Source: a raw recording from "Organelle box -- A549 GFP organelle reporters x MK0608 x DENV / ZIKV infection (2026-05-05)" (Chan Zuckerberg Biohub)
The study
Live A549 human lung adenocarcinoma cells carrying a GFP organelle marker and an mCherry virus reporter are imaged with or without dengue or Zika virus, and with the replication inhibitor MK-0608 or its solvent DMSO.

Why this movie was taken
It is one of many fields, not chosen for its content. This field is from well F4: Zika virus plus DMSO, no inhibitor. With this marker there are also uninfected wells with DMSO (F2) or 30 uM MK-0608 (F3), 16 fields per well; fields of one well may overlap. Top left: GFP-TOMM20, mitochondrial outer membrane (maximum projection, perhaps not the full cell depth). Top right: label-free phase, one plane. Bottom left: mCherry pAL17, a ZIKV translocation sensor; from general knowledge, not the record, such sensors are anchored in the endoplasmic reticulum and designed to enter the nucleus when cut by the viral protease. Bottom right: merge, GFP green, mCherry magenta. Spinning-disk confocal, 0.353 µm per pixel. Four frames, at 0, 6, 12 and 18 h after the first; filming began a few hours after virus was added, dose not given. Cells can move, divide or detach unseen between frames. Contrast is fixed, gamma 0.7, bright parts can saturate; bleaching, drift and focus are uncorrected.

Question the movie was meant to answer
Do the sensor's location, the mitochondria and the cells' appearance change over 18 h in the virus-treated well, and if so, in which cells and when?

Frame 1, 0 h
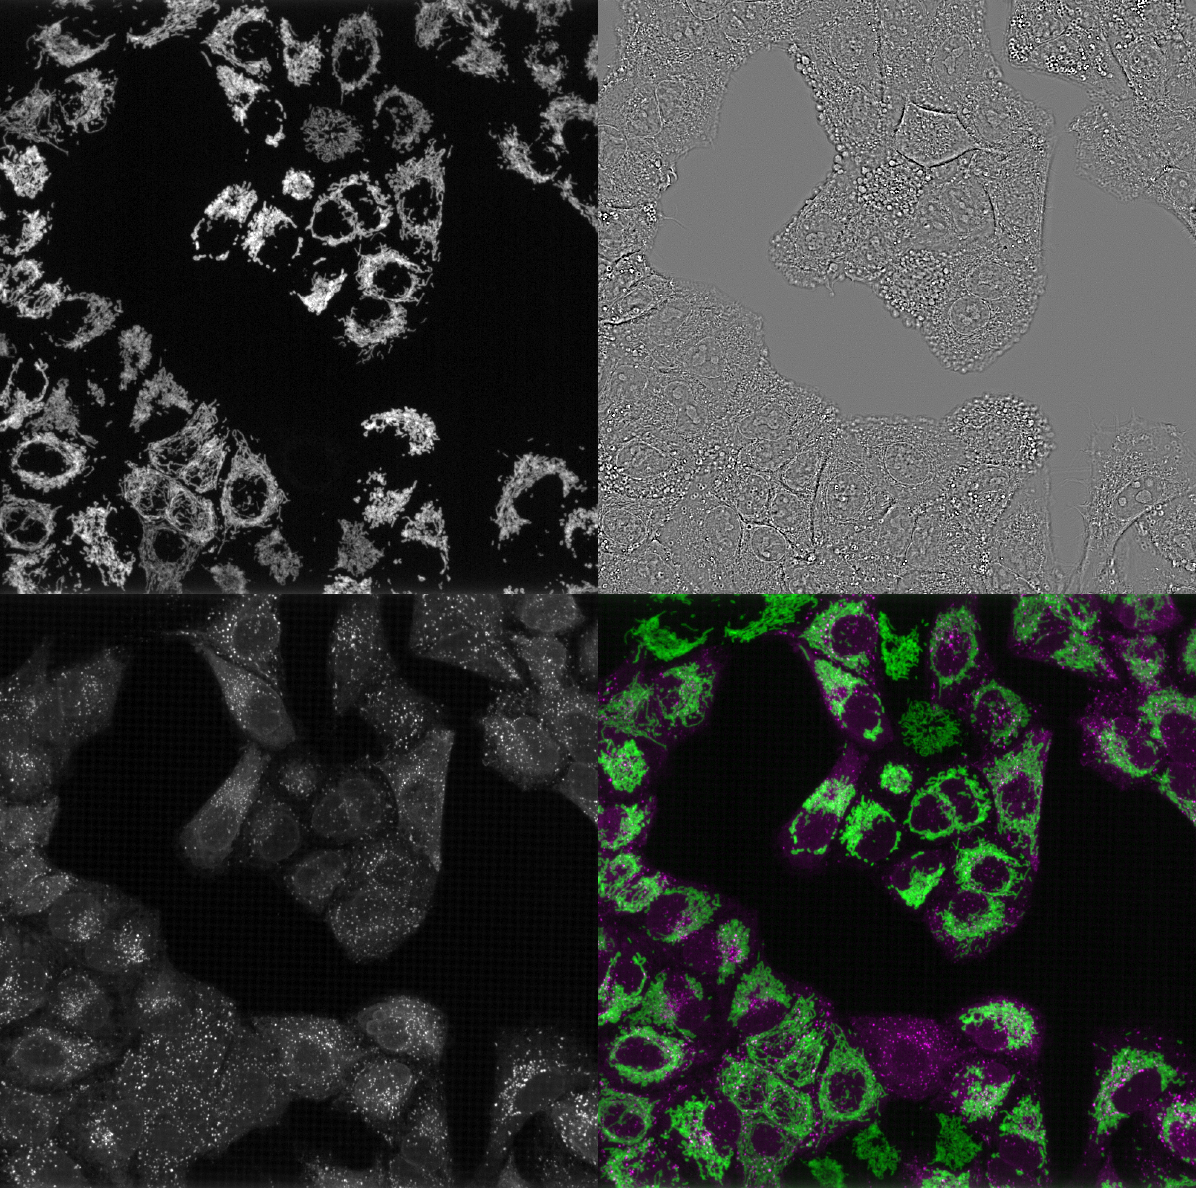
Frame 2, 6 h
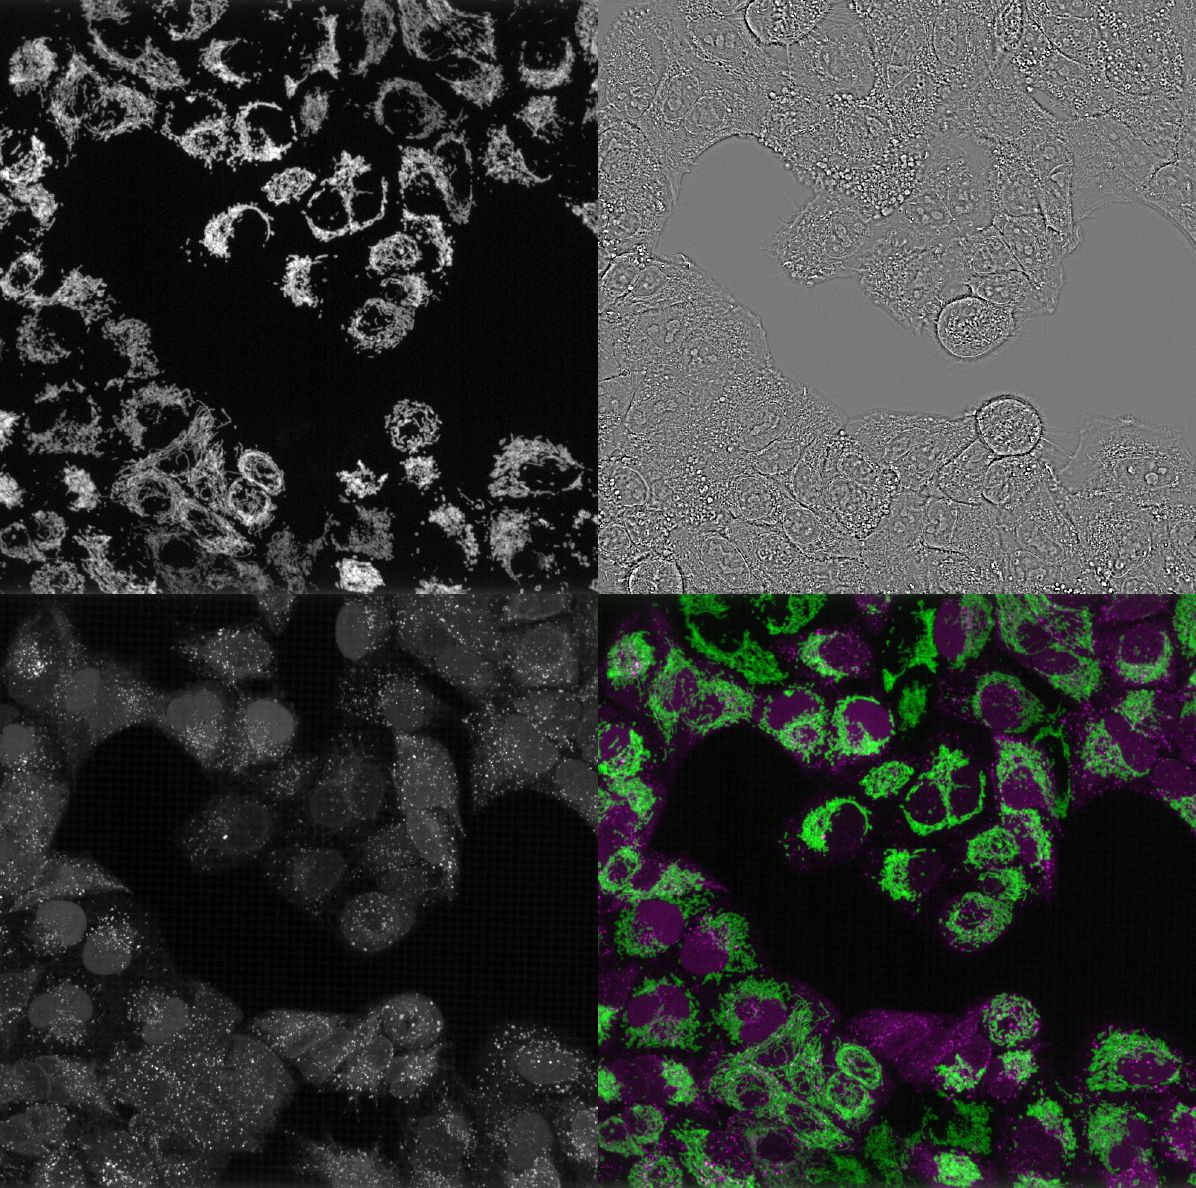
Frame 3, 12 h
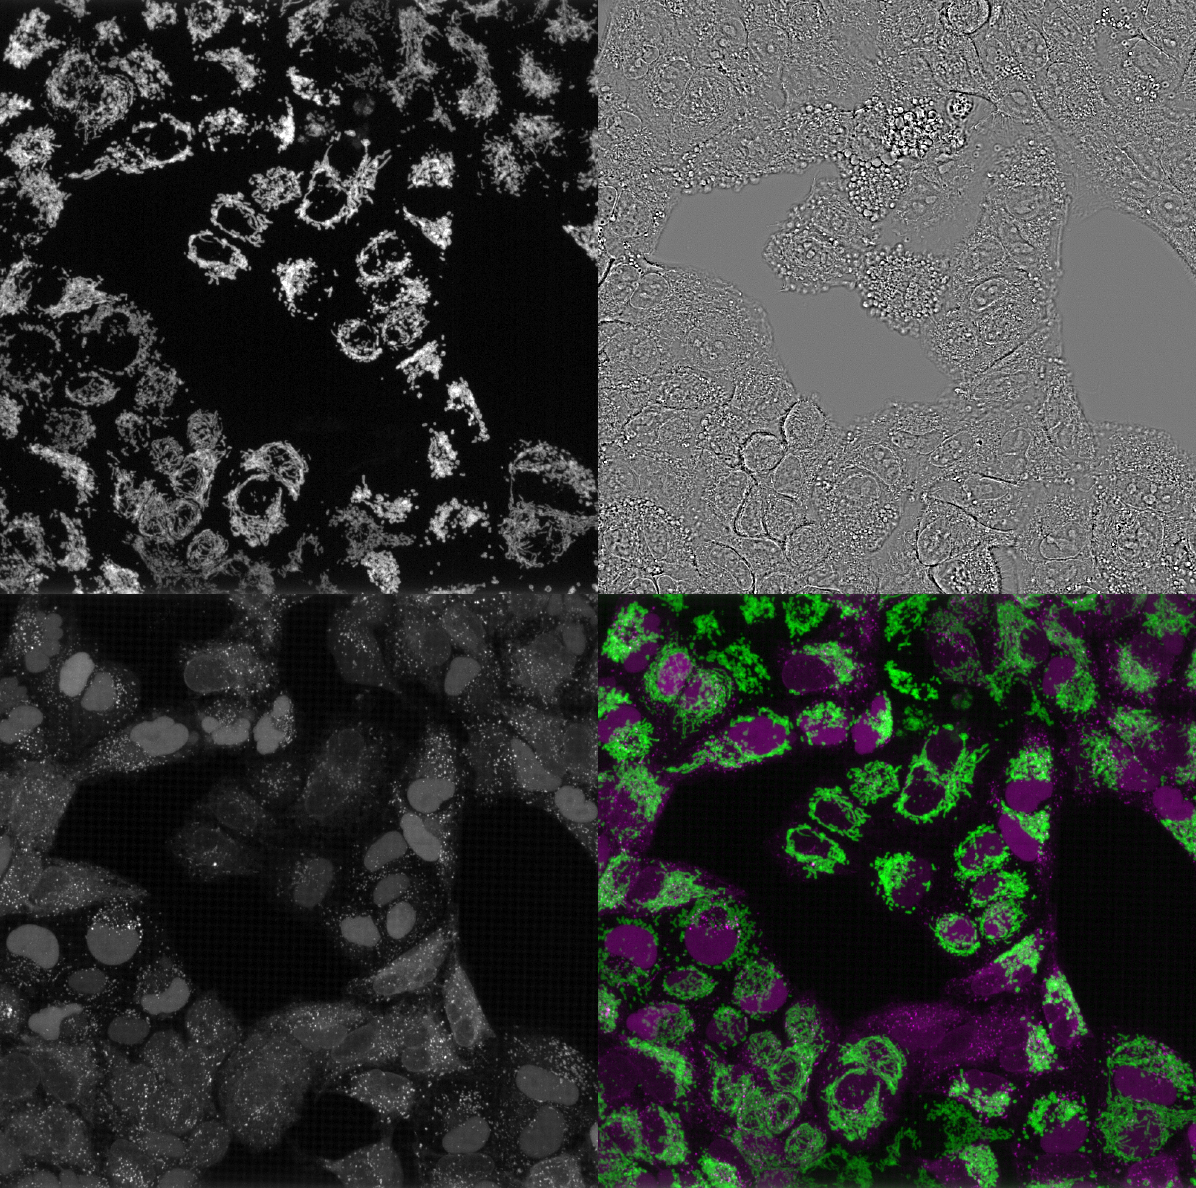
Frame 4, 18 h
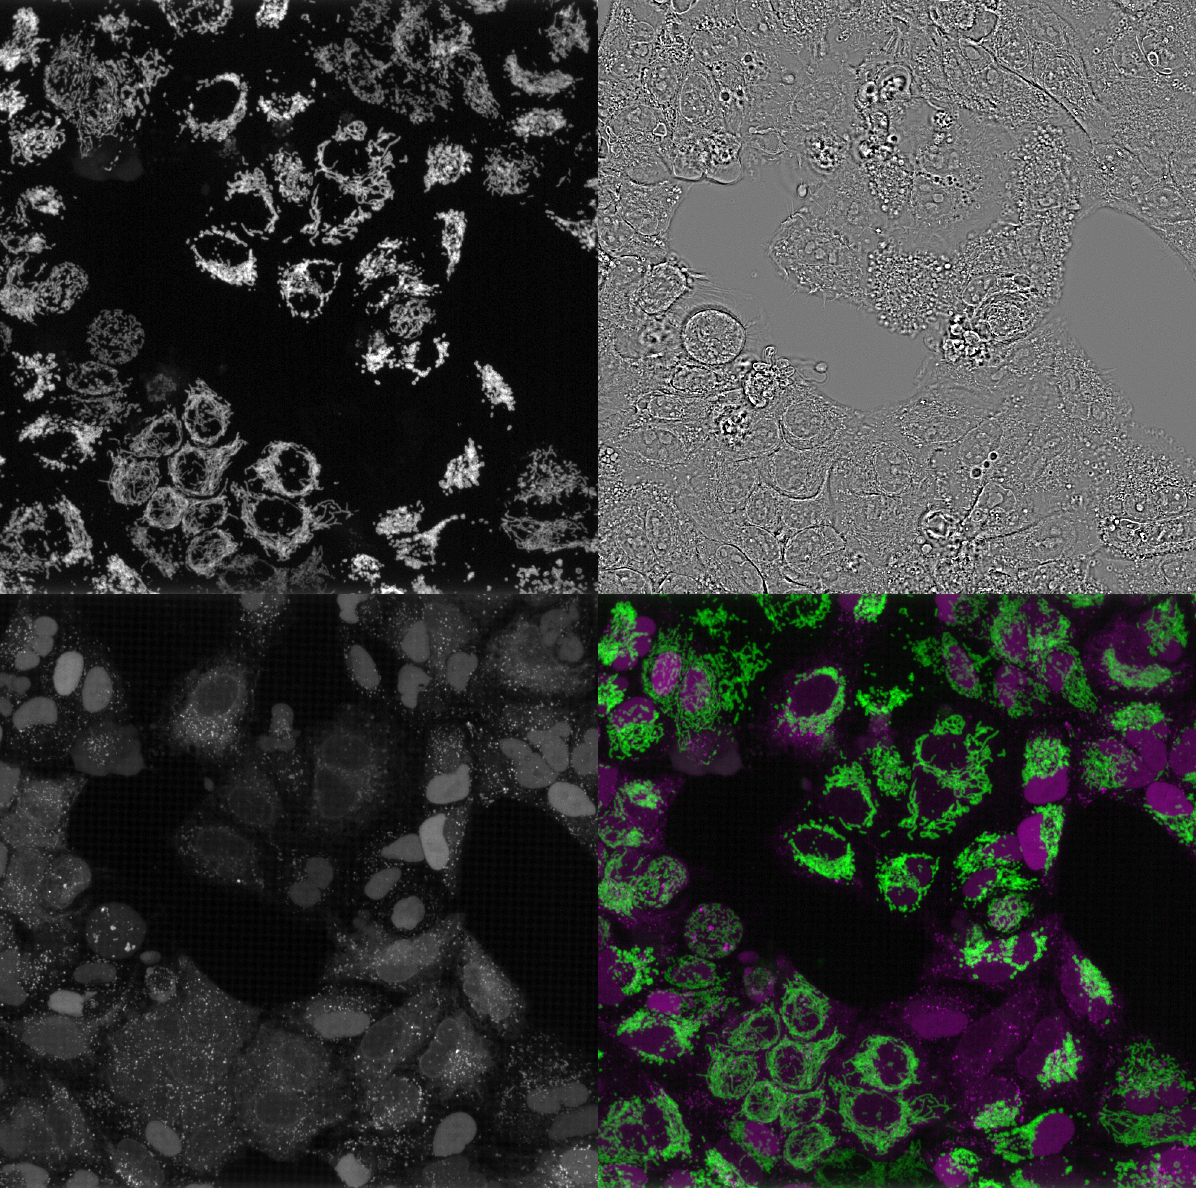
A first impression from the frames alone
A coherent patch resists sensor conversion, keeps long mitochondria and seems to keep dividing beside positive cells. The cells of this cluster keep dim nuclei and mostly long tubular mitochondria through 18 h, although neighbours convert by 6 to 12 h. They draw in at 12 h and reappear as more, smaller cells with long tubules at 18 h, which suggests division. They carry cytoplasmic sensor and puncta, so absent reporter is an unlikely explanation. Their contiguity suggests a clone or a local state rather than random escape. A heritable difference in entry or replication, a local interferon response, or simply no infection could each explain it.

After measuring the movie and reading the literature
A growing cell patch stays sensor-negative amid Zika
In one Zika-treated field, a touching patch went from five cells to nine over 18 hours with none of the nine showing the infection sensor in the nucleus, although a sixth cell in the same sheet and many cells around it did; whether the patch was uninfected, slow or protected was not tested.

The tests that would give the cause (viral antigen, interferon readout, lineage tracing, later frames) are not in this dataset. What follows is a description of one patch in one field, chosen because it stood out.

Five contiguous A549 cells in the lower sheet became nine by 12 and 18 h (by eye). At 18 h 9 of 9 have nuclear/ring sensor ratios below 1.3, and nuclear signal stays at 63-109 units throughout, while nearby converting nuclei reach 158-215 at 12 h. The right-hand cell is a pair by 6 h; the other four are seven by 12 h. Mitosis was not filmed, so division is inferred.

Evidence against a clean, coherent, resistant patch comes from the same measurements. One dimmer-TOMM20 cell in the sheet converted (ratio 2.48), leaving 9 of 10 unconverted. Two patch nuclei read 1.33-1.35 at 12 h, and the ratio is noisy: 4 of 30 uninfected seeds exceed 1.5.

The patch has long mitochondria (ends index 5.6 at 18 h against 8.1 in converted cells), but it was already at the long end at 0 h. Whether long mitochondria go with non-conversion is undecided: unconverted cells outside the patch differ little from converted ones in F4_3 by ends (7.8 against 8.1) but have longer objects (161 against 106 px), look longer by ends in F4_15 and F4_13, and shorter in F4_6, with 3-11 unconverted cells per field.

Unconverted cells do sit together in F4_3: 0.63 against 0.30 expected, p=0.0004; p=0.004 after removing four inferred sisters, p=0.03 without the patch. Seeds were incomplete and unblinded, with labels overridden in one direction. The other three fields give weak or threshold-dependent results and share the well; none shows an enlarging patch of this size.

Nuclei in similar-looking islands of F4_15 and F4_6 converted by 12 h. Only five bright seeds were measured, so this shows that the look is not fully protective, not that this patch's lineage is susceptible.

I favour cells not productively infected by 18 h, or late, that kept growing (0.50 for chance or spread). Inherited lower permissiveness (0.20), a silent sensor (0.15) and local interferon (0.10) remain open. Projection can distort mitochondrial length and hide faint nuclear signal, but not readily the brightening seen nearby.

No paper accompanies the record. The nearest opened paper, PMC5850402, shows unconverted A549 cells surviving beside dying converted ones; what remains new is the description of one enlarging contiguous patch. Antigen staining with lineage tracing in independent wells would decide.

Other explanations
1. Lower permissiveness of a lineage, about 0.20. For: contiguity, common look, clustering above label shuffling, a second contiguous unconverted group in the centre of this field. Against: cell E converts; nuclei in islands with similar puncta scatter convert by 12 h in F4_15 (3 seeds, 2.65-2.94) and F4_6 (2 seeds, 1.99-2.56). Those five seeds were picked because bright, other cells in those islands lagged (1.20 at 190,25 in F4_6), and similar scatter does not prove the same lineage. This argues only against the look itself being fully protective.
2. Local interferon state, about 0.10. For: IFN-I restricts ZIKV in A549 (PMC7290589, abstract only). Against: converted cells touch the patch and E lies within the sheet. Not measured.
3. Infected but sensor not cleaved or not imported, about 0.15. For: untested without antigen. Against: ordinary cytoplasmic sensor and puncta; E converts beside them.
4. Artefact or mistaken identity, about 0.05. Projection or overlying cytoplasm could hide a faint nuclear signal, and max projection can lengthen or merge mitochondria in flat cells; neither readily hides the 2-3 fold rise seen in nearby nuclei. With four frames, identities and sister pairs are inferred.

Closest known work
Nearest opened: PMC5850402 (passages), a protease-released ZIKV sensor in clonal A549 lines: less than 10% of unconverted cells died against about 80% of converted cells by 40 h after translocation. Same: live sensor, A549, surviving unconverted neighbours. Left as new: only the description of one enlarging contiguous unconverted patch; the passages read do not mention patches, division or mitochondria.
PMC13307960 (opened, passages): heritable states form spatial pockets in macrophages and set clonal susceptibility to Listeria. Same idea; other cell and pathogen.
PMC7785723 (opened, passages): ZIKV fragments mitochondria in step with viral protein, uninfected cells filamentous; other cells, and it cites elongation in Huh7.
PMC10374626 (abstract): cell state predicts HSV-1 infection. PMC7290589 (abstract): IFN-I restricts ZIKV in A549.

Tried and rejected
Nuclear/ring ratio as a lone classifier: 4 of 30 uninfected hand seeds read above 1.5 and 6 of 30 above 1.26, so it makes false positives; 10 labels over two ZIKV fields were overridden by eye, all toward converted, and clustering was not recomputed without overrides.
Puncta scatter as a fate predictor: patch 1.24-1.35, neighbours 1.08-1.32, islands with converting cells 1.23-1.32; overlapping, no use.
Mitochondrial shape as a fate marker: mixed. Ends, converted vs unconverted non-patch at 18 h: F4_3 8.1 vs 7.8; F4_15 10.9 vs 8.3 (n=7); F4_13 12.0 vs 7.7 (n=4); F4_6 10.6 vs 12.2 (n=3). Weighted length F4_3 106 vs 161 px, F4_15 123 vs 104, F4_13 77 vs 112, F4_6 74 vs 67. No override was applied there.
Whole-field ends index: ZIKV fields rise from 8.0-8.5 to 9.4-10.9; F2_4 flat at 8.2, F2_10 peaks at 9.7 and ends 8.7.
Reporter absence: unlikely in the patch, but a giant cell in F4_15 has almost no mCherry. Not done: growth rate in uninfected wells; MK-0608 wells, which are uninfected and cannot show rescue.

